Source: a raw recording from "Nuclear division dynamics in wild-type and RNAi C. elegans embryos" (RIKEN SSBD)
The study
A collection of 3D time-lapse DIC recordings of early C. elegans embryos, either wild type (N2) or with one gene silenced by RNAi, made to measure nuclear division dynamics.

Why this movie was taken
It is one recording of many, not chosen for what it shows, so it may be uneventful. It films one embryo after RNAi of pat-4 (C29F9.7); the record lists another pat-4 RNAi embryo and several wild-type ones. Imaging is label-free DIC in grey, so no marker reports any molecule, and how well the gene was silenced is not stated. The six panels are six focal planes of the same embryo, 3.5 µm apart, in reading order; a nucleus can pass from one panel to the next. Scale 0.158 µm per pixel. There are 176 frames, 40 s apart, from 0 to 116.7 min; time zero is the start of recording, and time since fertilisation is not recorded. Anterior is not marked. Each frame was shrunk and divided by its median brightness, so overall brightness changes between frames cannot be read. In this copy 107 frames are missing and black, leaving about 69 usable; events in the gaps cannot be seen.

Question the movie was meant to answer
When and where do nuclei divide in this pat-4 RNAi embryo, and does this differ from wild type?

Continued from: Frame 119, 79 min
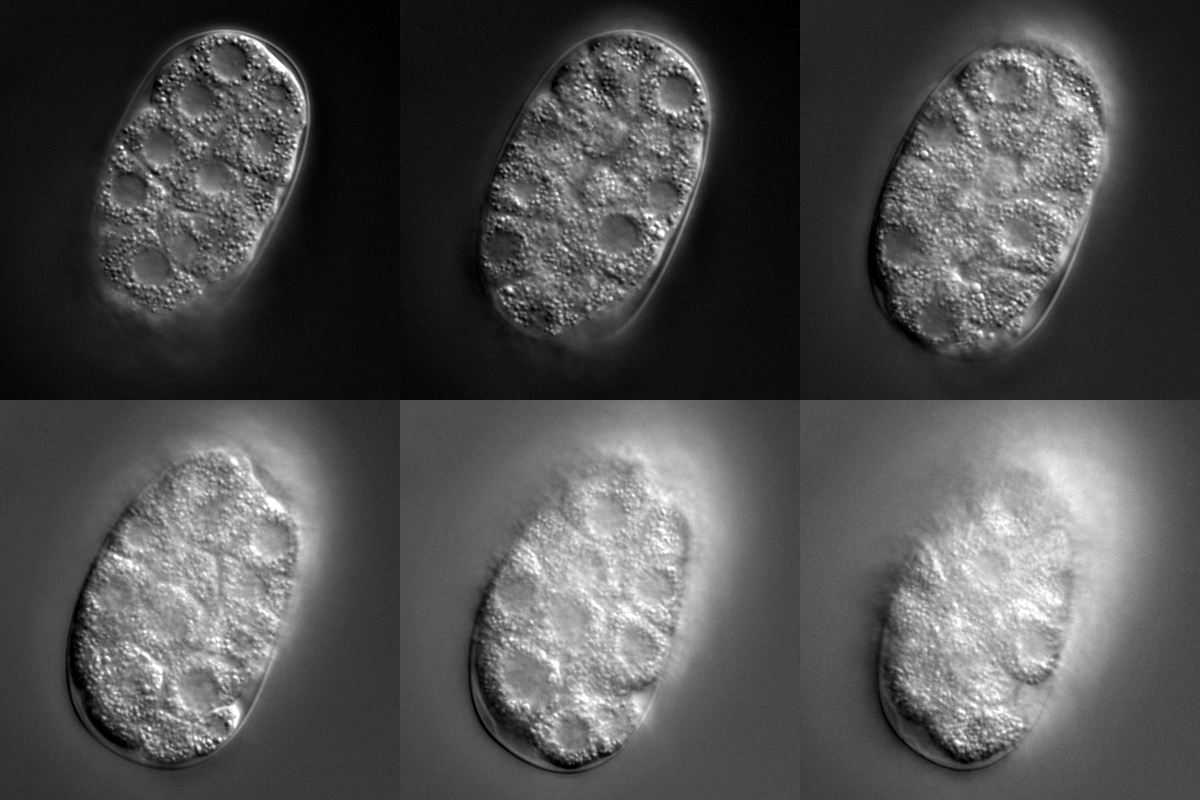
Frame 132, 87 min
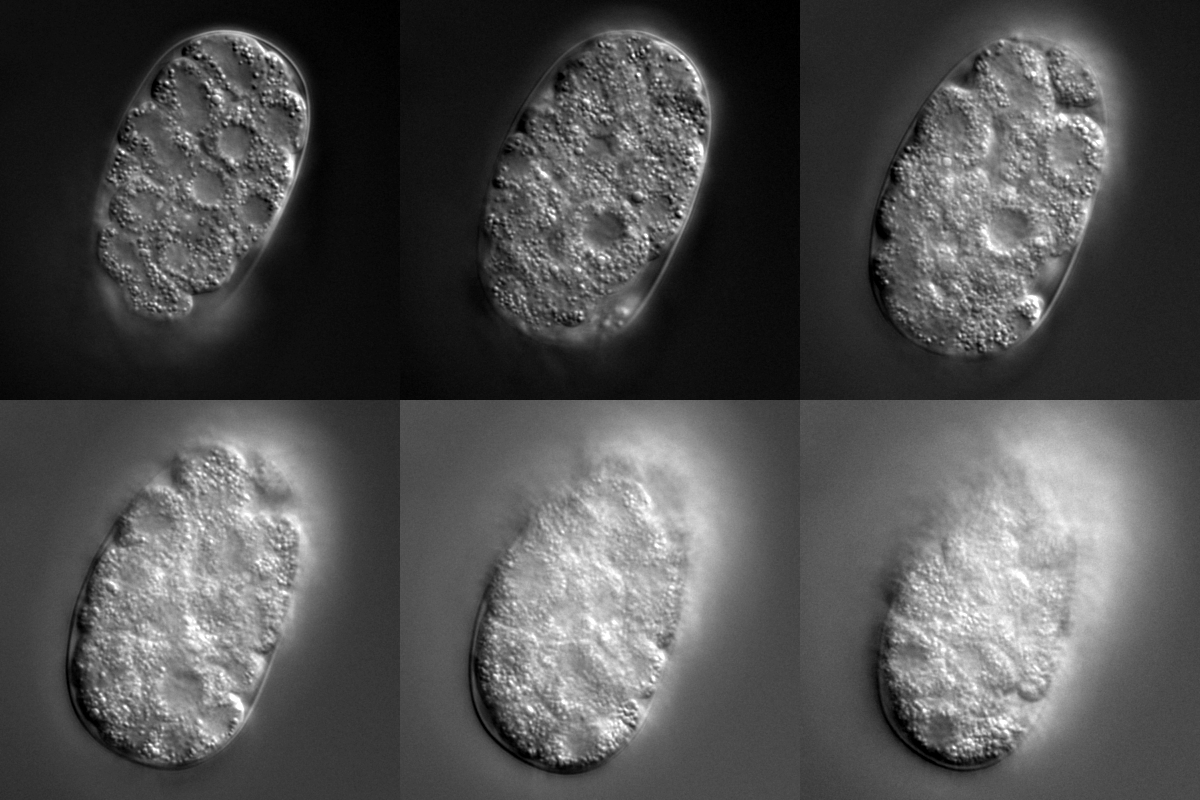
The AB-descended cells enter another nearly synchronous mitosis, the round expected to take them from 16 to 32. Many dorsal and anterior nuclei are still crisp at 85 min but lose their edges by 86 min. By 87 min elongated or irregular clearings replace several of them, so envelope breakdown and spindle assembly probably spread through these cells within about two minutes. Anterior cells round up and reopen notches, consistent with actomyosin stiffening the mitotic cortex. Completed daughters are not yet clear. This round comes over 20 minutes after the last, against about 15 before; wild-type AB cycles lengthen too.

Two dorsal-posterior nuclei also fade, but I cannot tell whether they belong to AB or C descendants.

The probable E daughters behave differently: one large nucleus stays crisp beneath the ventral side, as does another in the deeper planes, fitting their prolonged cycle. Two upper-plane nuclei, perhaps MS descendants, also remain intact. Ingression is not clearly further advanced, and no pat-4 defect is evident.

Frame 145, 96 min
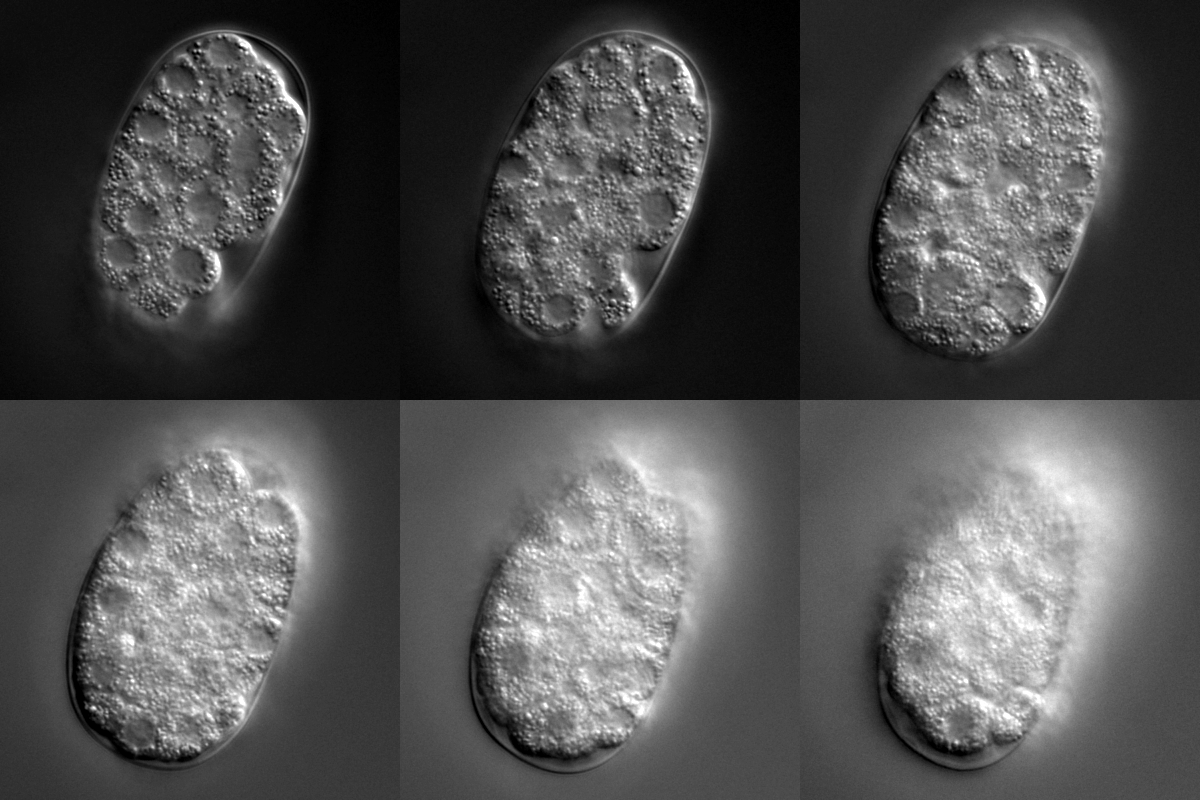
The AB-descended cells finish their division: by 92 min small round nuclei have replaced the fading ones and irregular clearings of 87 min, and they are larger and crisper by 96 min, so the cells are back in interphase. Not every pair is traceable, but this fits about 32 AB cells and an embryo of roughly 44.

The slower lineages now follow. One large upper-plane nucleus near the ventral side, probably an MS descendant's, gives way from 93 min to an elongated granule-poor zone along the embryo's long axis, which suggests a spindle; no furrow is clear. A neighbouring clearing behind it also enlarges and lengthens, so a second MS descendant may be dividing too.

By 92 min both probable E-daughter nuclei lie about 12–14 µm beneath the nearest surface, up from 9–10 µm at 86 min, which fits continued internalisation. The better-placed one then loses its smooth disc between 92 and 95 min, and the other can no longer be followed. They may have entered mitosis, as wild-type E daughters do after ingression, although displacement in depth is possible.

Small clefts open between central cells, perhaps blastocoel spaces. A ventral-posterior gap also widens beside a rounded cell whose nucleus swells, possibly D or P4. These movements fit gastrulation, but closure of the surface over the E cells is not seen. No pat-4 defect is evident.

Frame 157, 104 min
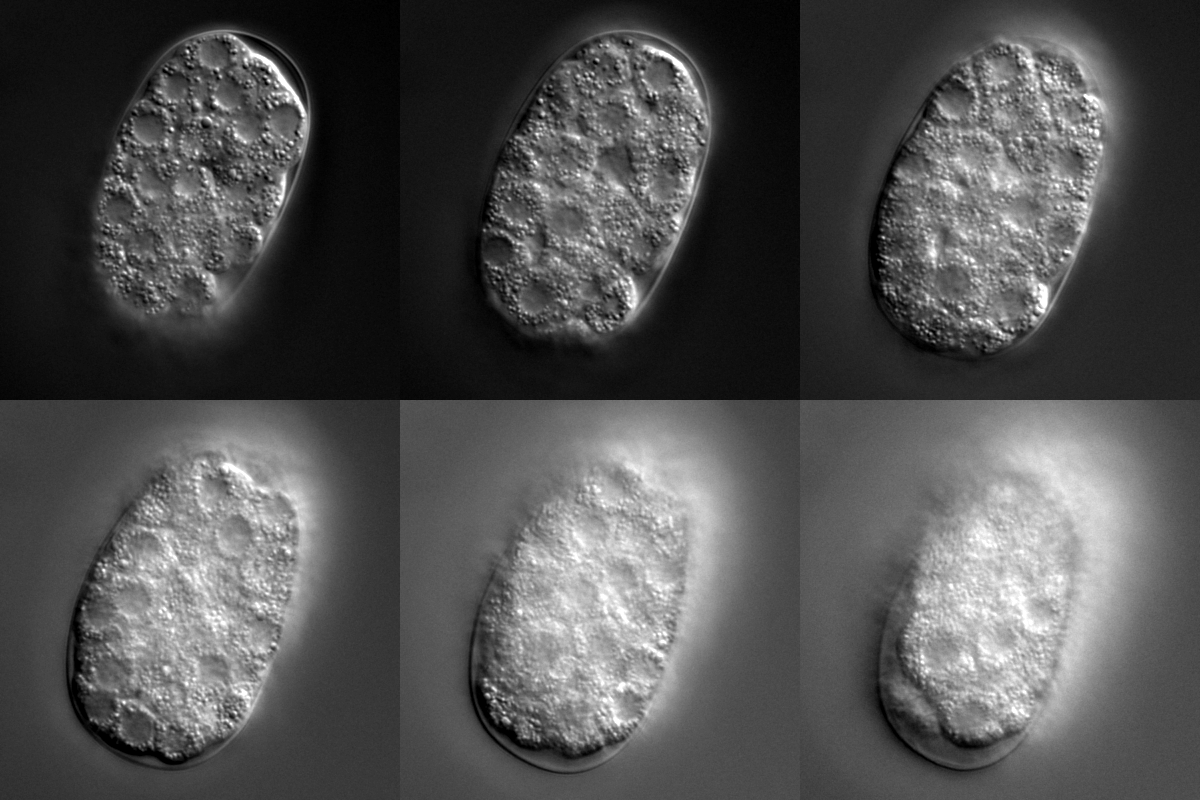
The probable MS descendant completes its division, and neighbouring cells close the ventral-posterior gap. By 99 min its elongated spindle zone has gone, and the posterior end of that territory bulges into the gap. From 101 min a small rounded lobe borders the gap, while a round nucleus lies further forward near the ventral surface. These are probably the two daughters, separated along the long axis as the spindle predicted.

The gap is almost closed by 104 min, perhaps as cells spread and adhere over the ventral side, as in wild-type gastrulation. However, the posterior nuclei sink from the top plane, and in the deepest plane a space opens on the opposite flank, so rolling or tilting of the embryo probably contributes. The E daughters' division and ingression remain unconfirmed.

Most traceable AB nuclei stay round and intact, without another synchronous round, consistent with their lengthening cycle. A large deep posterior nucleus also stays intact from 99 min. No pat-4 defect is evident.

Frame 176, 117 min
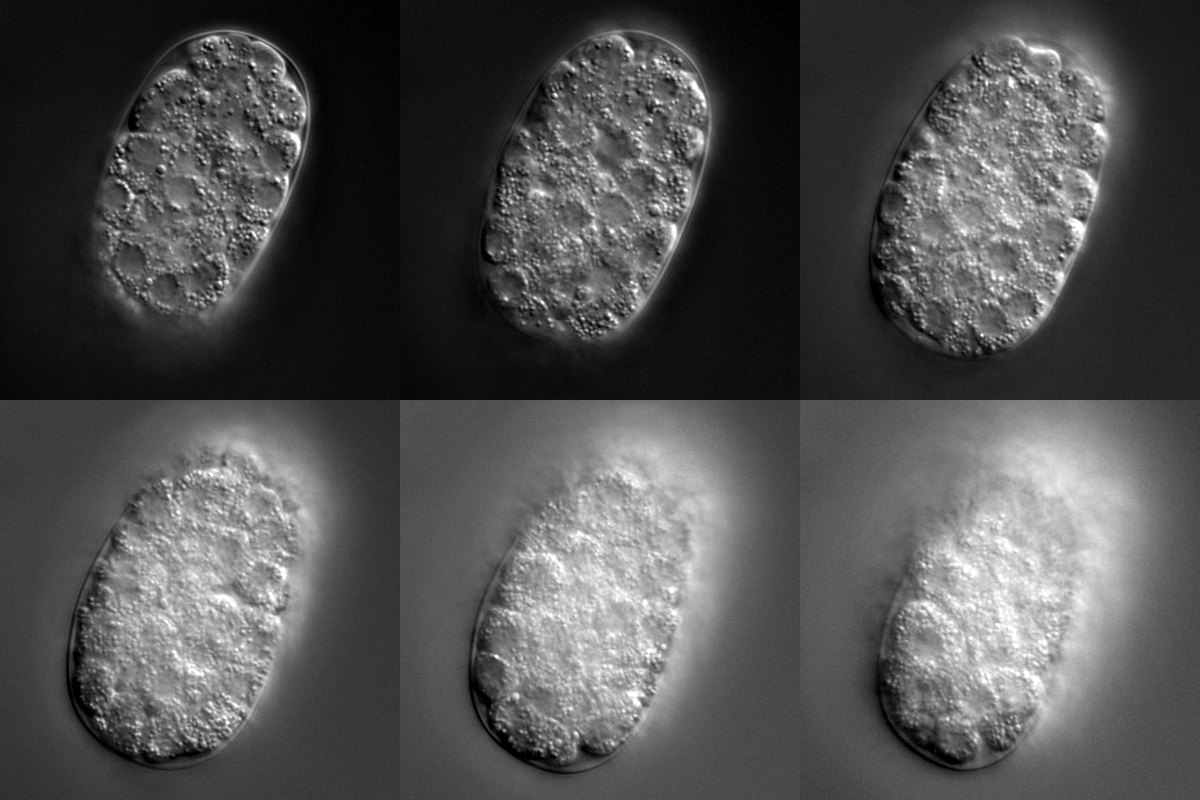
The AB-descended cells go through most of their next division round, the one expected to take them from 32 to 64. Their nuclei stay mostly round and crisp to about 109 min. By 112 min many dorsal and anterior ones have lost their round outlines, and at 114 min elongated clearings, probably spindles, lie among small rounded lobes. By 117 min deep notches line both flanks, as mitotic cortical stiffening and cytokinesis would produce, and several small, crisp nuclei further back suggest that some cells are already in interphase. Sisters cannot be paired, so I cannot confirm that every cell divides. Envelope breakdown at about 109–112 min comes roughly 25 minutes after that of the last round, continuing the lengthened AB cycle.

Posteriorly, several modest nuclei replace the two that stood out in a middle plane, so C descendants may have divided too, although movement in depth is possible. Cells now fill both the ventral-posterior gap and the deep space on the opposite flank, which rolling alone would not explain. Complete E ingression remains unconfirmed.

The recording ends with no obvious pat-4 division defect, although knockdown is unverified and later lineages are only partly traceable.

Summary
This embryo turns one large cell into many without growing: mitotic spindles divide the yolk-filled cytoplasm, while inherited polarity gives sister lineages different sizes and clocks. At 0 min the pronuclei lie together; by 4 min the first spindle lies along the long axis, and by 5 min the zygote is dividing into a larger AB and a smaller P1. AB enters mitosis by 17 min and P1 follows, giving four cells by about 21 min. The AB descendants then divide in near-synchronous rounds around 30–36, 44–50, 62–65, 86–92 and 109–117 min. P1 descendants divide more slowly and in order: EMS before P2 (by 38 min), then MS and E (52–57 min) before C (by 59 min), with P3 probably dividing at 62–65 min and the MS daughters at 71–79 min. Cells bulge as they divide and flatten together in interphase, probably through changing cortical tension and adhesion. From 71 to 92 min the probable E-daughter nuclei move inward by about 4–5 µm, as expected in gastrulation, but closure of the surface over these cells was not established.

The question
Largely answered for the AB rounds, partly for the rest. Division begins along the long axis, with AB divisions leading and P1 descendants following, and I saw no missed division, reversed order or obvious spindle-placement defect. Four wild-type recordings of the same dataset give a control for timing. In one, examined closely to 35 min, AB loses its nucleus by 17 min, the four-cell stage comes at about 21 min and the ABa and ABp nuclei fade at about 30 min, as here. Bursts of cell movement that mark AB rounds in the wild types are about 14, 14–15, 16–17, 24–25 and 26–28 min apart, except that the later rounds were unclear in one. The corresponding steps here are about 14, 15, 17, 24 and 25 min, each uncertain by a minute or two because of missing frames. The schedule is therefore not visibly altered. The P1-lineage order was judged against published wild-type lineages rather than traced in these controls, late sisters cannot be paired, and knockdown is unverified. A subtle difference cannot be excluded, nor can pat-4 be called dispensable; maternal protein could also remain.

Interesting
1. The AB cycle lengthens from about 14–17 to about 24–25 minutes after the 62–65 min round, and does so in wild type too, so it is normal development rather than a pat-4 effect. Published measurements put the lengthening in the time between mitoses, which grows as cells shrink (PMC4309120). In that work, embryos with cells about twice the normal size did not cycle faster than a minimum, so size is not the whole control. Falling maternal cell-cycle regulators are my guess; altering CDC-25 levels in histone-labelled embryos would test this.

2. AB cells repeatedly bulge during division and flatten afterwards (47–50 min, and again around 87–96 min). Cycling cortical tension may periodically loosen contacts and help cells rearrange. The shape cycle is fairly clear; its role is a guess. Myosin and cadherin imaging, with laser cuts of the cortex or mild myosin inhibition, would test it.

3. The probable E-daughter nuclei sink while a dorsal AB nucleus holds its depth, and a ventral-posterior gap widens by 96 min, is nearly closed by 104 min and is filled by 117 min. In wild type, neighbours covering the E cells pull back when AB cells divide and then reseal (PMC3583717), which would fit a gap that opens just after the 86–92 min round. Embryo rolling may contribute, since a space opens deep on the opposite flank; I am fairly confident of the inward nuclear movement and not of the gap's cause. Membrane-labelled lineage tracing, correcting for whole-embryo rotation, in pat-4 RNAi and wild-type embryos would separate these.

